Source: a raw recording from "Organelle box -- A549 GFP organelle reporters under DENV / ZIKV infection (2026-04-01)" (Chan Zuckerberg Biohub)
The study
Live A549 human lung adenocarcinoma cells, each well carrying one GFP-tagged organelle marker (SEC61B, TOMM20, EEA1 or CLTA), were imaged in 3D on a spinning-disk confocal. Wells were uninfected, or had Dengue or Zika virus added, with two wells per condition. The collection allows each organelle to be compared across these conditions over time.

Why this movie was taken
It is one of 17 EEA1 fields from the Zika wells (C5, C6); this one is from C6. Nobody chose it for what it shows, and it may be uneventful. Left: GFP-tagged EEA1, a marker for early endosomes, as a maximum projection that may not span the whole cell depth (gamma 0.7, fixed contrast; the brightest parts can saturate). Right: label-free phase of the same field, one plane. Only 4 frames, at 0, 6, 12 and 18 h after the first; filming began a few hours after virus was added, and the dose is not given. Scale 0.352 µm per pixel. No channel reports which cells are infected. Cells can move, divide or detach unseen between frames. Bleaching, drift and focus are uncorrected.

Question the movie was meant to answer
Do the amount, brightness or arrangement of the EEA1 signal, or the shape and number of the cells, change over 18 h in a well given Zika virus, and if so how?

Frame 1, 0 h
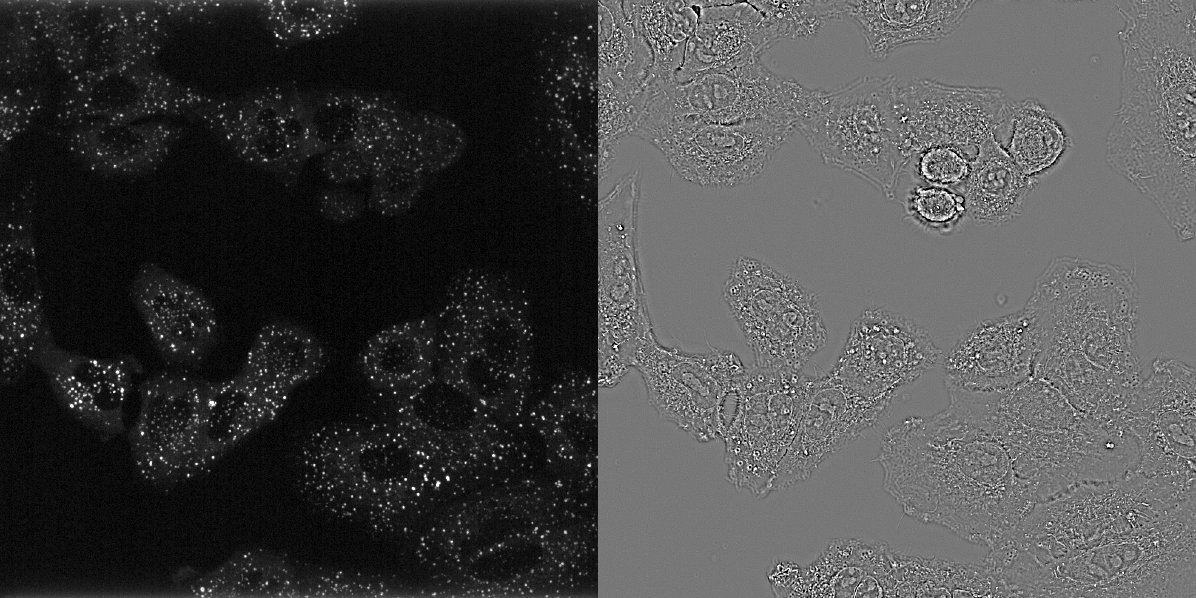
These A549 cells are running routine endocytic traffic. Early endosomes receive cargo from the plasma membrane and sort it for recycling or degradation. EEA1 cycles between cytosol and endosome: active Rab5 and the lipid PI3P recruit it to the membrane, where it tethers vesicles for fusion. The puncta therefore report endosomes carrying EEA1, and the faint haze between them probably reports the unbound pool, which is largely excluded from the dark nuclei.

From other work, Zika enters mainly by clathrin-mediated endocytosis, fuses from acidified endosomes and then replicates on ER membranes. Because filming starts hours after virus addition, much of the first entry has probably passed, so the movie mostly tests whether later infection or stress alters this compartment. Nothing here identifies infected cells.

At this point the endosomes are mostly small, separate and scattered through the cytoplasm; those overlying nuclei probably lie above or below them in the projection. Cells differ, and one at the left edge of the central group holds larger, brighter clusters, which could be fused or crowded endosomes or higher expression. Most cells are flat and well spread in islands with open space around them. A few in the upper island are rounded and refractile, two of them adjacent, consistent with division or loosening attachment; one frame cannot separate these.

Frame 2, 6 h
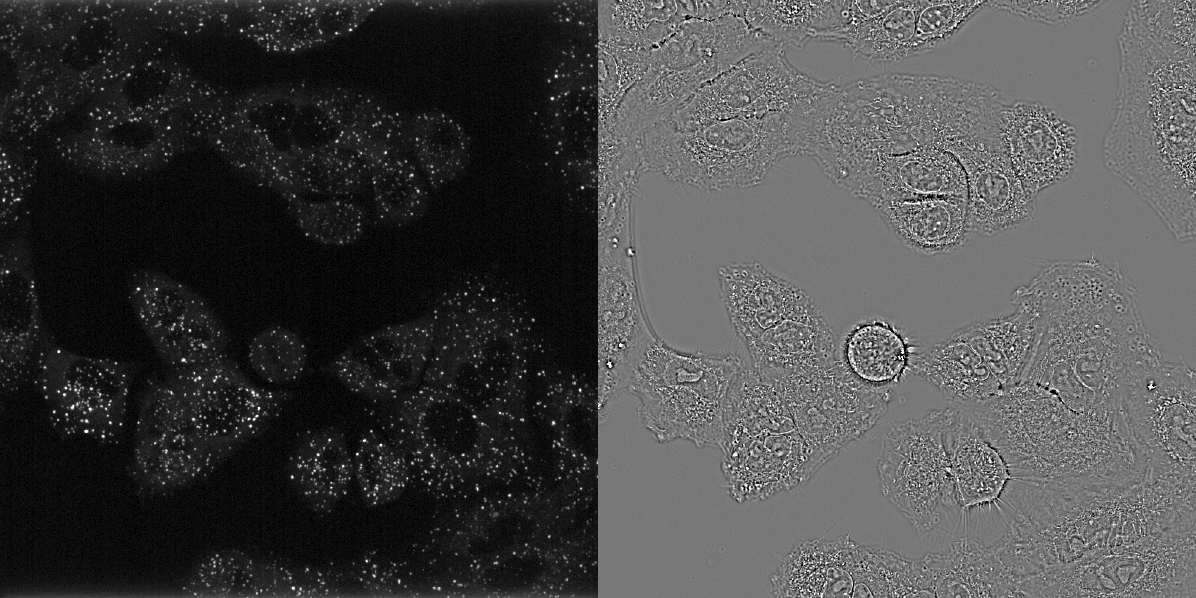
These cells are still proliferating, and mitosis explains the largest changes. The adjacent rounded pair in the upper island has flattened into two neighbours sharing a border, favouring recently divided daughters re-spreading over the detachment I had left open. Below, a broad, single-nucleus cell has been replaced by two compact cells, one still edged with retraction fibres. They are probably new daughters, and both carry many EEA1 endosomes, so the compartment was shared between them. In the right-hand island a cell that had one large nucleus has probably divided too, since two smaller nuclei now lie side by side there.

Beside the central group, another cell is now spherical with short adhesive fibres. Its EEA1 haze fills the interior, with only a faint elongated dark zone in place of a round nucleus. That fits mitosis after nuclear envelope breakdown, although early death could also round a cell. About twenty puncta are resolved and few are bright; the projection may miss part of so tall a cell, so this need not mean that EEA1 has left the membranes.

Elsewhere endosomes remain separate and scattered, at about 70 per 1000 µm² of cell as before. The cell with large clusters now carries more numerous, better separated puncta, as if some clusters have dispersed. No field-wide EEA1 change or cell loss suggests a Zika effect yet, but infected cells cannot be identified.

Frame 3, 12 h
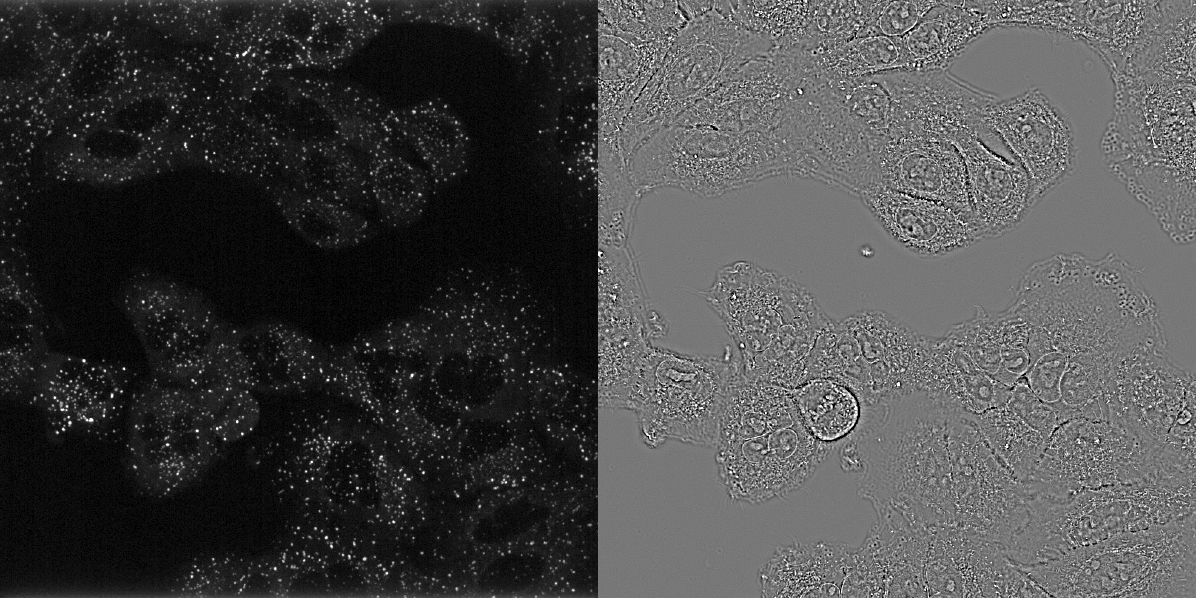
The cells keep dividing and spreading, and the monolayer is knitting together. A different cell, at the edge of the central group, has now rounded and is most likely in metaphase: a band of condensed material crosses it, as chromosomes aligned on a plate would, and the EEA1 haze drops to a little over half along that same band while filling the rest of the cell. Several of its puncta stay bright, so EEA1 can remain on endosomes at this stage of mitosis.

The sphere beside the central group is gone. In its place lies flat cytoplasm with what look like two nuclei and a normal scatter of endosomes, bridging the gap to the neighbouring island. This supports mitosis over death, though the division itself fell between frames. The compact pair below has flattened into a broad sheet in which a straight border splits a central nuclear region. Endosomes gather mainly on the outer sides of that region, probably as each daughter re-forms its perinuclear traffic.

The cell with bright clusters persists, and endosomes elsewhere remain small and separate. At the right edge, a flat cell now has many vesicle-like bodies lining its thin margin, where few were evident before, without matching EEA1 puncta. No Zika-specific response is evident, although uninfected cells could mask one.

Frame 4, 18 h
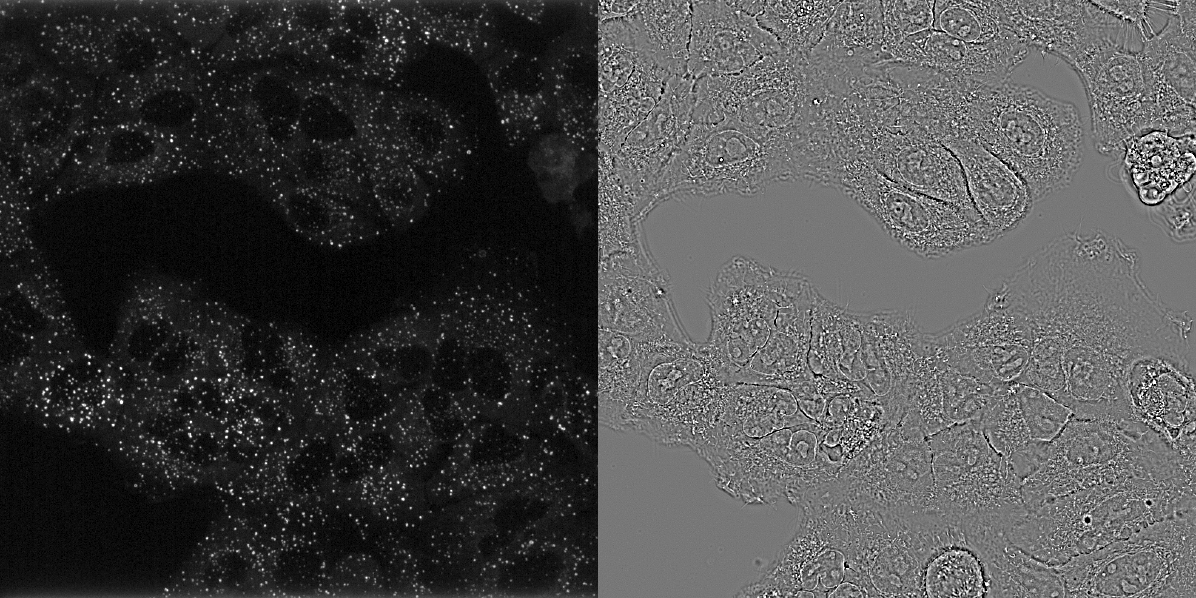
The population is still growing and closing its gaps, but one cell now appears to be dying. At the right edge, where flat cytoplasm lay at 12 h, a cell has contracted into a refractile, blebbed mass. Its EEA1 is mostly diffuse, with puncta at roughly a third of the usual density, suggesting loss from endosomes, although height above the focal range could hide some. Unlike the smooth spheres earlier, this lobed shape favours apoptosis. Zika could cause it, but so could ordinary culture death. Farther along the same edge, a second cell has drawn in to a thick, granular, ragged-edged mass but keeps many bright puncta; it may be under stress, or still re-spreading after division.

The metaphase-like cell of the central group has gone; compact cells, one patch of them granular, fill its place. Division and re-spreading are likely, though their lineage is unseen. Endosomes there are more crowded and brighter than at 12 h, perhaps from perinuclear gathering or thicker cells, but their brightness is only slightly above what this group showed at 0 h. The bright-cluster cell has joined this group, and a new smooth sphere at the bottom is probably mitotic.

Most cells keep small, separate endosomes. Over 18 h, division and spreading dominate, with no uniform EEA1 response attributable to Zika.

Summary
Early endosomes receive material taken up at the plasma membrane and sort it for recycling or degradation. EEA1, recruited by Rab5 and PI3P, tethers them for fusion. In these A549 cells the compartment persists as many small, dispersed puncta while the population grows. At 0 h the cells form islands, with two adjacent rounded cells in the upper one. By 6 h that pair has flattened side by side, a compact pair replaces a broad cell below, and another cell is spherical. By 12 h flat cytoplasm with apparently two nuclei occupies the sphere's place, the compact pair has spread, and a different cell has rounded with a metaphase-like plate. By 18 h the islands below have largely joined and compact cells with crowded endosomes occupy that rounded cell's place. One blebbed cell at the right edge is probably dying, a second there has contracted but keeps its puncta, and a new sphere at the bottom is probably mitotic. Repeated rounding and re-spreading, with one probable metaphase, favour division, although no cell was caught splitting.

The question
The movie answers partly. Cells cover about 60% of the field at 0 h and 80% at 18 h, cell number appears to rise, and shape changes mostly fit mitosis and spreading. Total EEA1 signal rises with cell cover, by roughly 40%, while puncta stay at about 70 to 76 per 1000 µm² of cell and their typical brightness falls only slightly. Two uninfected fields, one from each control well, behave similarly: cover rises to about 90%, density stays between about 70 and 80, and rounded mitotic and blebbed cells also occur. Local crowding appears in the central group at 18 h, and the blebbed cell then shows mostly diffuse EEA1. Neither change can be assigned to Zika. Infected cells are unmarked and four frames miss fast events. A weak, late or minority-cell effect remains possible; in neural progenitors, death was minimal at 24 h and rose from 48 h after infection [PMC7697661]. A strong, field-wide collapse or clustering of early endosomes did not occur.

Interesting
1. Two rounded cells differ: the 6 h sphere has few bright puncta, whereas the 12 h metaphase-like one keeps several. Rounded cells in uninfected wells, some with visible plates, also carry mostly modest puncta, so the 6 h sphere looks ordinary. EEA1 binding may vary with mitotic stage, or expression may differ between cells. Low confidence. Image every few minutes with DNA and PI3P reporters.

2. At 18 h, a granular patch lies where endosomes are crowded in the central group. Most rings seen there in phase are nuclear outlines, and small ring-like vesicles were plainer in this group at 0 h, so progressive vacuolation is not shown. Zika does cause ER-derived vacuoles in other cells [PMC6971992]. Re-spreading after division could explain the crowding; its cause is uncertain. Stain for Zika envelope protein and an ER marker.

3. The large cell of the right-hand island carries vesicle-like bodies in its thin outer region in all four frames, set back from the edge at 6 h. Almost none has a matching EEA1 ring; one faint EEA1 structure about 3 µm wide lies beside them at 18 h. Similar bodies occur in uninfected cells, so Zika is not needed. They could be macropinosomes past their EEA1 stage, since such vacuoles carry EEA1 only early [PMC4973667], or other vacuoles or membrane folds. Low confidence, since the phase is one plane. Test with fluorescent dextran uptake and a membrane dye.

